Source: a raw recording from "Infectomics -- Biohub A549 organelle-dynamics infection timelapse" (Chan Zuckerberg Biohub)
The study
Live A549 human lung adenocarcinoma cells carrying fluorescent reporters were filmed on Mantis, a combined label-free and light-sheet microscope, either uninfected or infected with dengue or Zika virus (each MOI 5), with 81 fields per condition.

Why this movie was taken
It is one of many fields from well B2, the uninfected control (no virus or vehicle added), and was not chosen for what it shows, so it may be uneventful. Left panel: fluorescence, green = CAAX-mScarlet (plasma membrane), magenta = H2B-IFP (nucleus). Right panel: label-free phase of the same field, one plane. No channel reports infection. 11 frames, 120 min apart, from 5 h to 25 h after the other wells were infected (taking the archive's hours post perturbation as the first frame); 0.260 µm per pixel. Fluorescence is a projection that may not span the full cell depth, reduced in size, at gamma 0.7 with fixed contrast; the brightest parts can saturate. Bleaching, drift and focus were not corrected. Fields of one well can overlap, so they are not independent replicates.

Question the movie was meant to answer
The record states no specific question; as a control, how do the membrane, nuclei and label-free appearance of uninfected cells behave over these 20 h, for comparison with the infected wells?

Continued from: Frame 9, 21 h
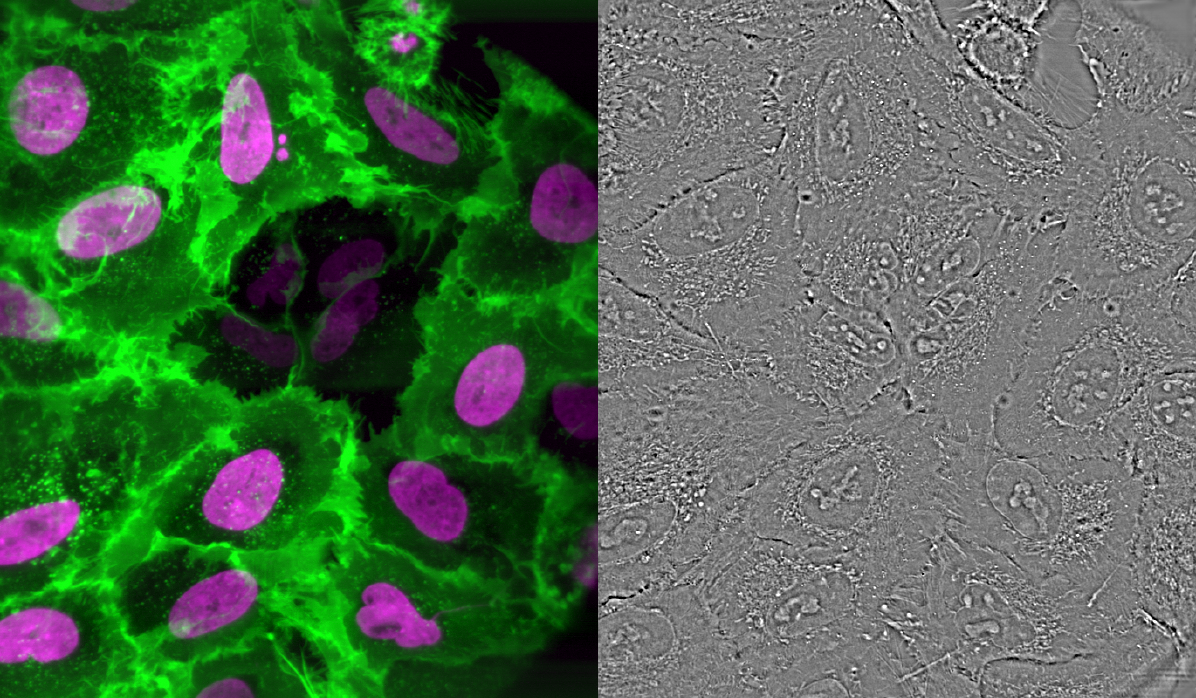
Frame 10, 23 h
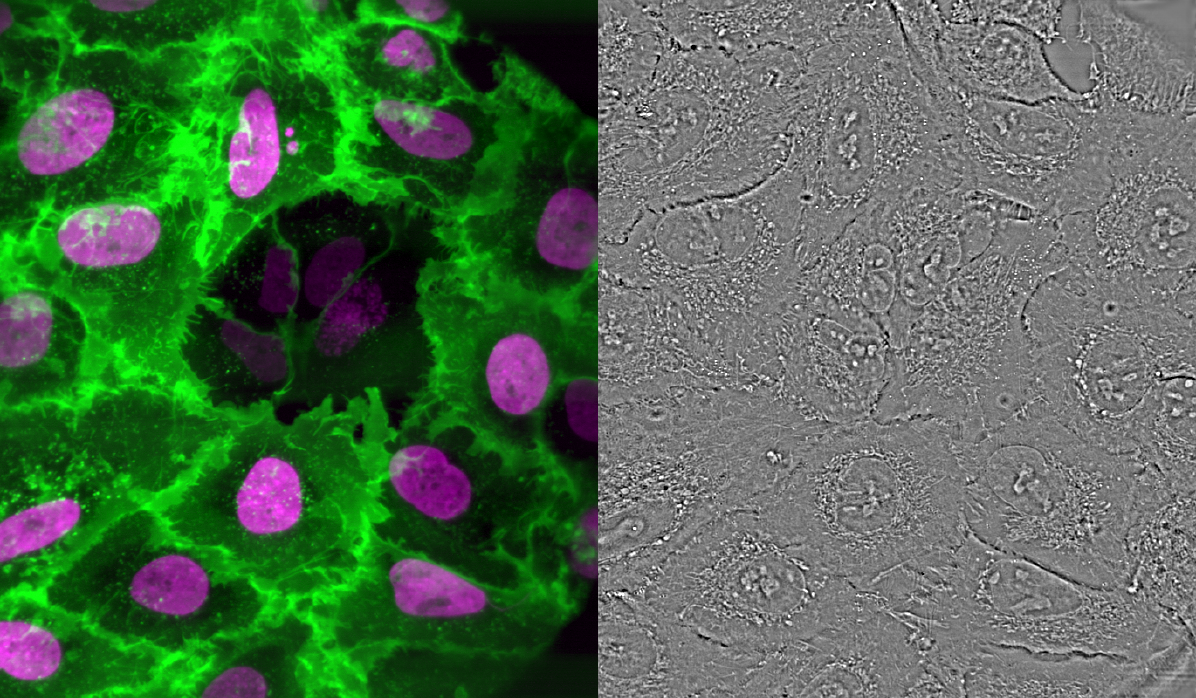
A second weak expresser is now entering mitosis: the lower right nucleus, smooth at 21 h, has become a field of separate H2B clumps and short threads. Phase no longer shows its nucleoli or outline, and granules fill the area. As in the left cell at 19 h, this fits late prophase or prometaphase without clear rounding. The nucleus just above keeps smooth H2B and visible nucleoli, with a CAAX strand between them, so this asynchrony now favours separate cells in the right-hand pair too. Divisions a few hours apart would suit related cells, but lineage is unproven.

The left daughters remain in interphase, and the upper one has lost its deep notch, so slow nuclear reshaping after mitosis is likelier than lasting damage.

The dividing cell at the top has given two respreading daughters: a small nucleus with nucleoli lies in a flat cell there, and another sits at the field edge. The adjacent gap has narrowed as they spread.

At lower right the chromatin tail on the formerly bridged nucleus has shortened and curled, and the nucleus has smoothed from a folded to a tapered outline, as expected once tension is lost. The probable micronuclei persist.

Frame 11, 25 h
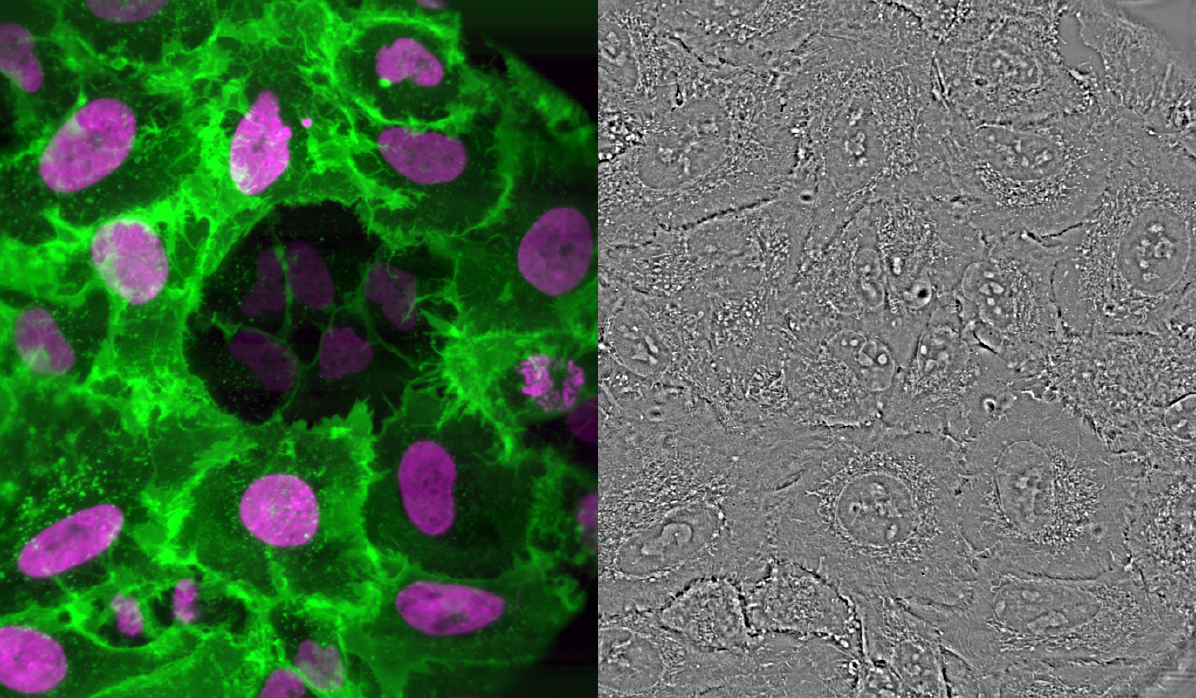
Division now dominates, with three cells at different stages of mitosis or just past it. The second weak expresser has finished: its condensed chromosomes have given way to two dim, smooth nuclei with nucleoli, separated by a CAAX strand, so the group now holds five nuclei. Both daughters remain weak expressers, as after the first division.

At lower left, one interphase nucleus has been replaced by two short, parallel H2B bars about 15 µm apart. Phase shows two compact cell bodies with a cleft between them, which fits telophase, with actomyosin probably having driven furrow ingression; abscission cannot be judged. Right of the weak group, a formerly smooth nucleus has resolved into separate, rod-like chromosomes spread around a clear centre, without nucleoli or a nuclear outline, inside a spiky, CAAX-rich cell that seems to have drawn in. This is prometaphase, with probable retraction fibres; dying chromatin would form smooth lumps instead.

The once-bridged nucleus at lower right keeps only a short H2B thread. One probable micronucleus is distinct; the other may be the bump now on the nuclear edge. Over 20 h, these uninfected cells crawled, overlapped and divided, without clear death.

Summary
These A549 cells form a nearly confluent sheet that keeps rearranging because its cells crawl, exchange neighbours and divide. Lamellae and filopodia advance at their edges, and probable retraction fibres trail behind. Small gaps closed and reopened, cells overlapped, and interphase nuclei turned or indented. A central group expressing both reporters weakly moved less; strands between its nuclei and their separate mitoses show it is most likely several cells.

Division ran through the movie. A lower-right cell probably divided between 5 and 7 h, and its daughters stayed joined by an H2B chromatin bridge, clear from 11 h, about 80 µm long at 13 h and probably broken by 21 h. A top-edge cell was in late anaphase or telophase at 11 h, and another at 21 h. The left weak expresser had condensed chromosomes at 19 h and two interphase nuclei at 21 h; a second condensed at 23 h and had two nuclei by 25 h, when another cell was in telophase and one in prometaphase. No death was clearly seen.

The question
Partly. In this field, uninfected membranes stayed spiky and mobile, CAAX puncta came and went, and interphase nuclei generally kept smooth H2B and visible nucleoli. Mitosis transiently condensed H2B and removed nucleoli (19, 23 and 25 h), with recovery within one interval where it could be followed. Lobed nuclei, probable micronuclei, a chromatin bridge, and rounded, refractile dividing cells with gaps beside them (11 and 21 h) all occurred without virus, so none alone indicates infection. H2B brightness fell across the whole field, most steeply before 9 h and likewise in three other fields of this well, so bleaching is likely and dimming alone is not a biological change. One field with no infected comparison cannot give rates of division or death or show a viral effect. Two-hour gaps hide most of mitosis, and cells crossing the field edge limit tracking.

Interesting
The chromatin bridge outlasted its division by roughly 12 h while the sisters crawled apart, then left a slack tail that shortened. In other human cells, bridges have a median lifetime near 10 h and break when migration stretches them and actomyosin pulls [PMC7347108]; that fits here, but force was not measured and the partner had left the field. I am confident of the bridge, less of when it broke. Faster imaging with a BAF reporter and myosin inhibition would test it.

The weak expressers stayed together, and two divided within about 4 h, with all their daughters dim. This could reflect a clone with reporter silencing or low transgene copy number. I am fairly confident of heritable dimness over one division, less of shared ancestry. Longer lineage tracking, reporter copy-number assays and histone-deacetylase inhibition would test it.

The probable micronuclei may have budded from an interphase nucleus: a small lobe lay on its edge from 5 h, stood clear by 13 h, and was two bodies from 15 h, with no division of that cell seen. Micronuclei usually form after mitosis from lagging chromatids or bridges, though nuclear buds can also form in interphase [PMC2851613], and a micronucleus that had merely lain against the nucleus would look the same; confidence is low. Faster three-dimensional imaging with lamin and centromere markers would separate these.

